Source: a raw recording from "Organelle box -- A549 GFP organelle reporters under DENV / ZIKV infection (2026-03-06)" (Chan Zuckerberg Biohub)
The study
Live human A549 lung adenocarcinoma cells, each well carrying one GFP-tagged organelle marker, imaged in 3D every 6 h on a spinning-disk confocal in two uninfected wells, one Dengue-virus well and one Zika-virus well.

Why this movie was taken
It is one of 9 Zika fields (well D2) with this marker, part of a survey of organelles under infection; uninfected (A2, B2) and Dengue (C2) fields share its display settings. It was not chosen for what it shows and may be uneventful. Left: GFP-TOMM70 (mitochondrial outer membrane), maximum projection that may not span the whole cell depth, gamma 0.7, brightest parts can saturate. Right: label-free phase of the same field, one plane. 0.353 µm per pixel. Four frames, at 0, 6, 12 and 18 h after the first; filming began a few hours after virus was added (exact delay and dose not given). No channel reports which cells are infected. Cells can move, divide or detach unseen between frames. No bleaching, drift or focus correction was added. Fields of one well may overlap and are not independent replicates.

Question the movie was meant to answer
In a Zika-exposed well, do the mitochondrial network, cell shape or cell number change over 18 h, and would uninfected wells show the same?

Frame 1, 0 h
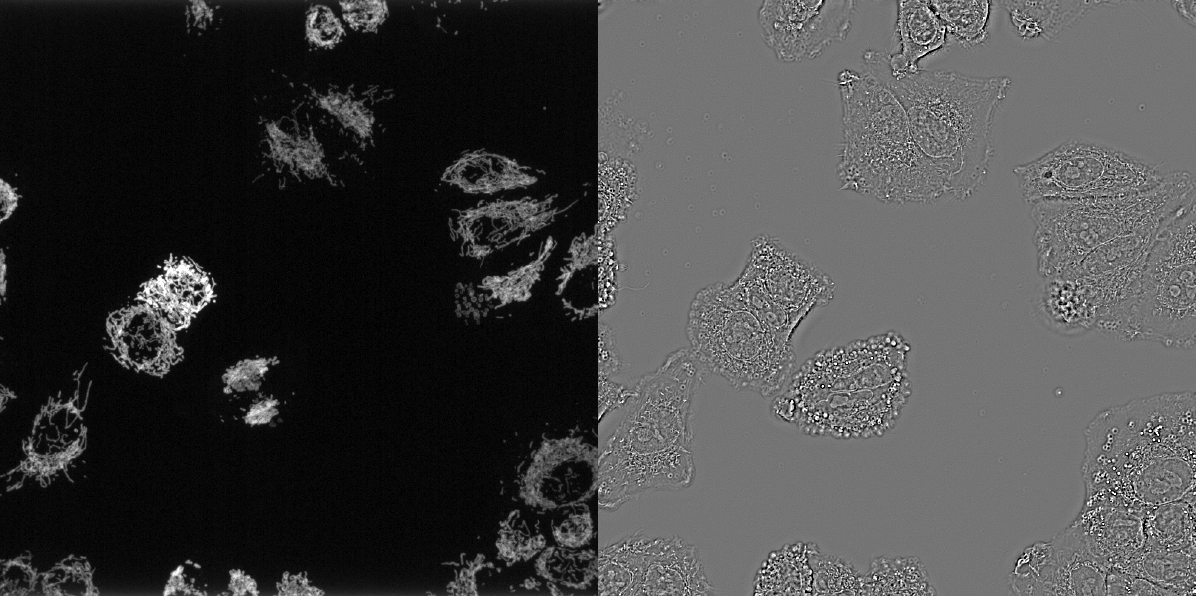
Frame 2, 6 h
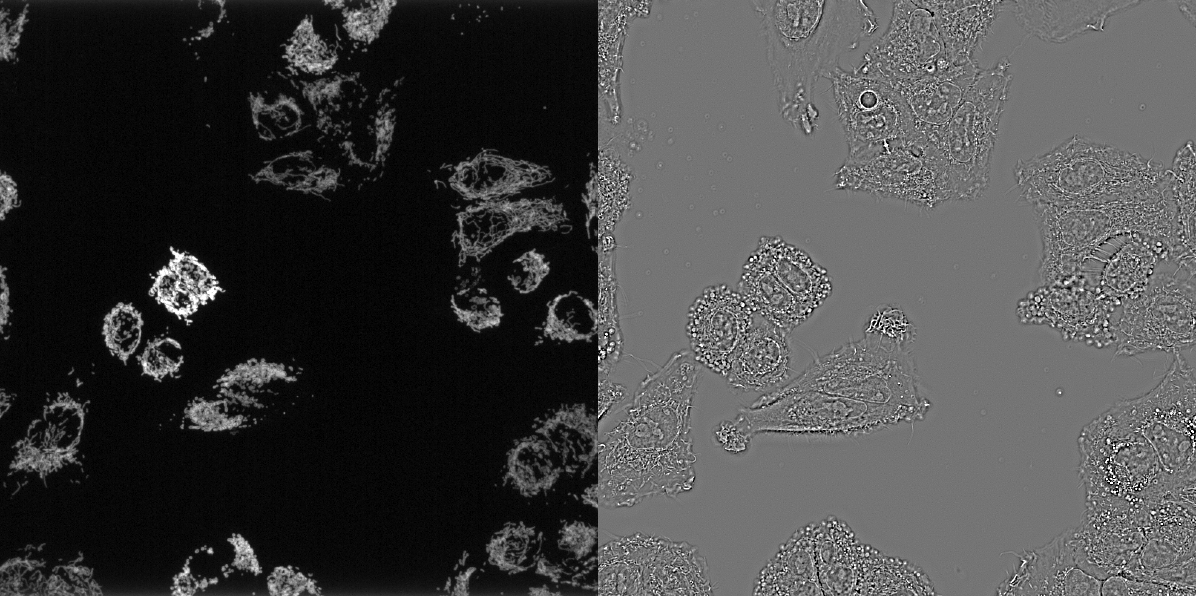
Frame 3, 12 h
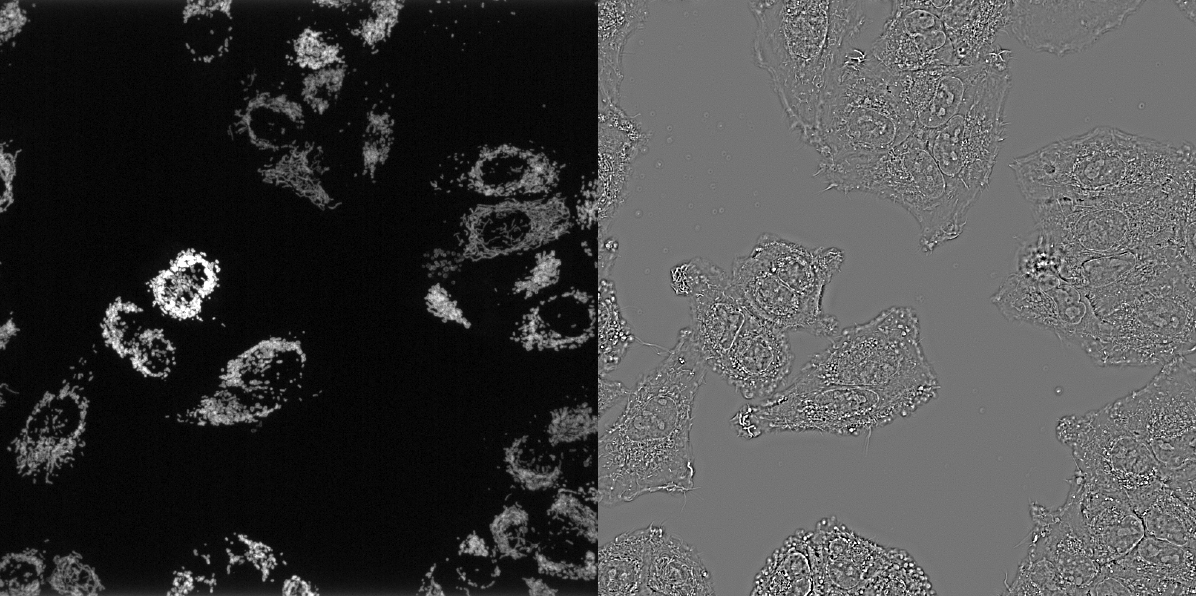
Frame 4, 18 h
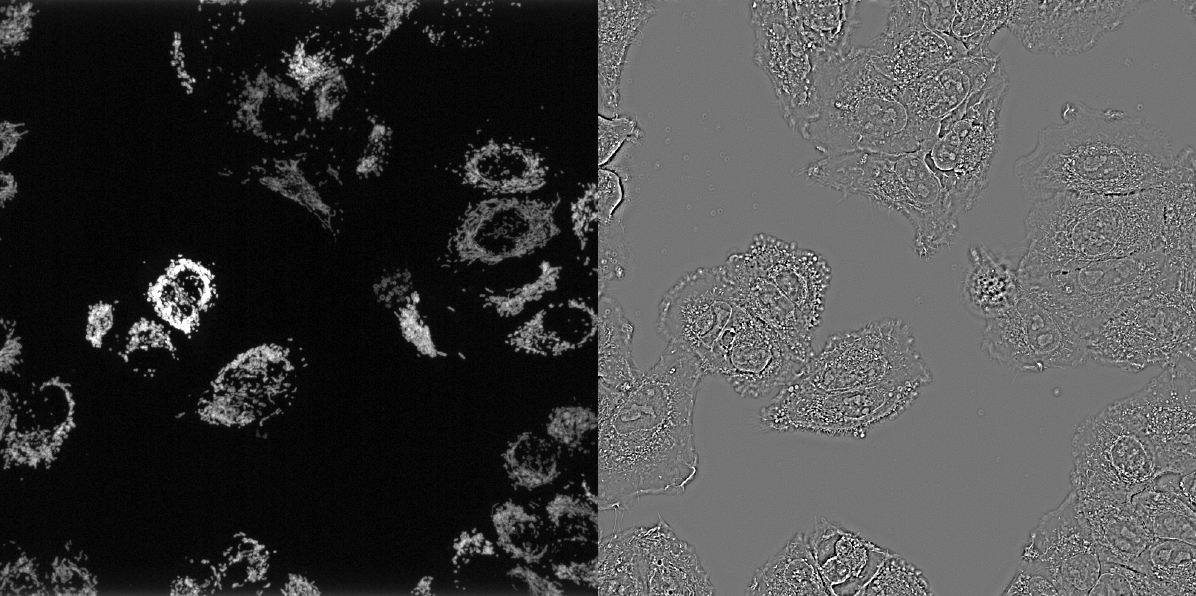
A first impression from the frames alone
Touching, apparently undivided neighbours take opposite mitochondrial courses. Frames: both cells have long tubules at 0 and 6 h. By 12 h the upper one holds short rods and dots around its nucleus with small pieces strewn to one side, and stays so at 18 h; the lower one keeps long tubules. The stray outlying pieces are fewer at 18 h. Inference: a cell-autonomous switch between 6 and 12 h, since medium, light and island are shared. Infection of one cell, cell-cycle stage or local stress could each trigger it. The loss of outliers could be inward transport, mitophagy or dimming.

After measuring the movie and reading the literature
Touching cells' mitochondria break up unequally under Zika
In a Zika-exposed well, two touching lung-cancer cells start with equally thread-like mitochondria, but by 12 h one cell's have broken into rods and dots while its neighbour's have shortened only slightly; three fields of that one well shift towards broken mitochondria and three uninfected fields hardly do, though neighbours that differ are just as common without virus.

The claim that contrasting neighbours mark infection came out against itself. At 18 h, 1 of 57 neighbour pairs in Zika fields is split into one tubular and one fragmented cell, against 5 of 79 in uninfected fields; large gaps are as common in both (10 of 57, 15 of 79). And no channel shows which cell is infected, so the cause of this pair's difference is untested.

What is seen is real. Mitochondria in a healthy A549 cell form long threads. Two touching cells begin that way. By 12 h the upper holds rods and dots, its detached pieces rising from 3 to 18, while the lower keeps its threads. An index of dot-like against thread-like shape reads 0.106, 0.114, 0.158, 0.160 for the upper and 0.108, 0.112, 0.128, 0.132 for the lower. The 12 and 18 h ordering survives 9 of 9 settings. The projection is unlikely to make it: both cells share each frame, and blurring the 6 h upper cell to nearly its 12 h sharpness gives only 0.117. But a projection can hide joins, so exact counts are soft.

'Opposite courses' is too strong. Both shift the same way, by different amounts. The upper cell is ordinary for its field; the lower lags.

The fields show the larger effect. Cells above the uninfected 90th percentile rise from 8 of 83 to 42 of 92 across three Zika fields, and go from 9 of 104 to 12 of 117 across three uninfected fields. Cells still at or below the uninfected median at 18 h are 11 of 92 and 49 of 117. Local crowding does not explain it. Two cruder measures did not show this separation, nor did mean branch length, and there is one Zika well, so a well effect remains open. Dengue was not examined.

I favour uneven, virus-driven fragmentation for the fields (0.75). For the pair, infection state or timing is the leading guess (0.45), with ordinary heterogeneity close behind (0.35). Fewer outliers at 18 h (18 to 14 pieces) cannot be assigned to transport or mitophagy.

No paper accompanies the record. Zika fragmentation is established: it scales with viral protein in neural cells, marks about 54% of retinal cells and begins by 4 h in trophoblasts. New here is only a live before-and-after view in A549. Staining the same cells for viral antigen, in several wells, would decide.

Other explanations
1. Ordinary cell-to-cell heterogeneity for the pair, about 0.35. For: split neighbours and large gaps are as common without virus. Against: the pair started equal (0.106, 0.108) and diverged, and static gaps do not measure divergence; tracking was too loose to count divergences in controls.
2. Well effect (medium, plating, reporter expression), about 0.2 for the field shift. For: a single Zika well, and the three fields are not independent. Against: the wells overlap at 0 h, local crowding does not alter the medians, and two uninfected wells stay nearly flat. Not excluded.
3. Uneven bystander or interferon response, about 0.1. Untested.
4. Cell cycle or mitosis, about 0.05-0.1 for the pair. For: cells below are rounded at 6 h. Against: neither of the pair is seen dividing and the change persists to 18 h.
5. Focus or projection, below 0.05 for the pair: neighbours share each frame, matched blur gives only 0.117, and detached pieces rise from 3 to 18. A maximum projection can hide joins or depth and makes exact counts and outlier loss unreliable.
6. Light damage, below 0.05: uninfected fields share the imaging and hardly shift.
Fewer outliers at 18 h: transport, fusion, depth loss and dimming cannot be told apart.

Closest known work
NEAREST: PMC7785723 (opened, passages): Zika in neural stem cells and SNB-19, fixed at 24 h; short rods and puncta, lower mean branch length, extent correlated with viral protein, fragmented mitochondria in ENV-positive cells, about 50% infection rate. Same phenotype and a cell-level link to infection, which this movie lacks; differs in cell type and in being fixed. Left as new here: only live before-and-after views in A549, in one well, without an infection readout.
PMC7381349 (opened, passages): Zika in RPE cells, MOI 0.1, 48 h; about 54% of cells fragmented. Same mixed population; fixed, other cells, later.
PMC10539660 (opened, passages): JEG-3, MOI 10, round and shortened mitochondria from 4 hpi, NS4A and Drp1-dependent; notes elongation in other cells. Same direction; fixed, no neighbour tracking.
PMC13288479 (opened, passages): A549; WNV-infected mitochondria broadly distributed at 16 hpi and condensed by 30 hpi. Same cell line; the mitochondria result is for WNV and concerns position.
PMC12713146 (opened, passages): live profiling of autophagy in Zika-infected cells, noting heterogeneity; not mitochondria.
PMC7290589 (opened, passages): E-protein staining of A549; no mitochondria.
Elongation in Huh7 after Zika (Chatel-Chaix 2016) is cited inside PMC7785723; the original was not opened.

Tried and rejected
Mean skeleton branch length over crude watershed cells at field scale: did not separate conditions; distorted by bright image edges and merged networks, so edges were excluded and a ridge-shape index used instead. That index was chosen after the first failed and no multiple-testing correction was made. Endpoint density and isolated-fragment fraction: no separation. A check failed (unsupported argument). Centroid matching across frames: too loose; jumps of at least 0.04 at 6-12 h were 2 of 51 Zika and 1 of 31 uninfected, so it gives no evidence for more switching under Zika and cannot date a switch. Field overlap search: peak correlation at most 0.15, not validated on a known overlap. Neighbour differences as a Zika signature: rejected. Cells are crude GFP regions, counts are not independent and cells were pooled across fields of a well; no p value is claimed.

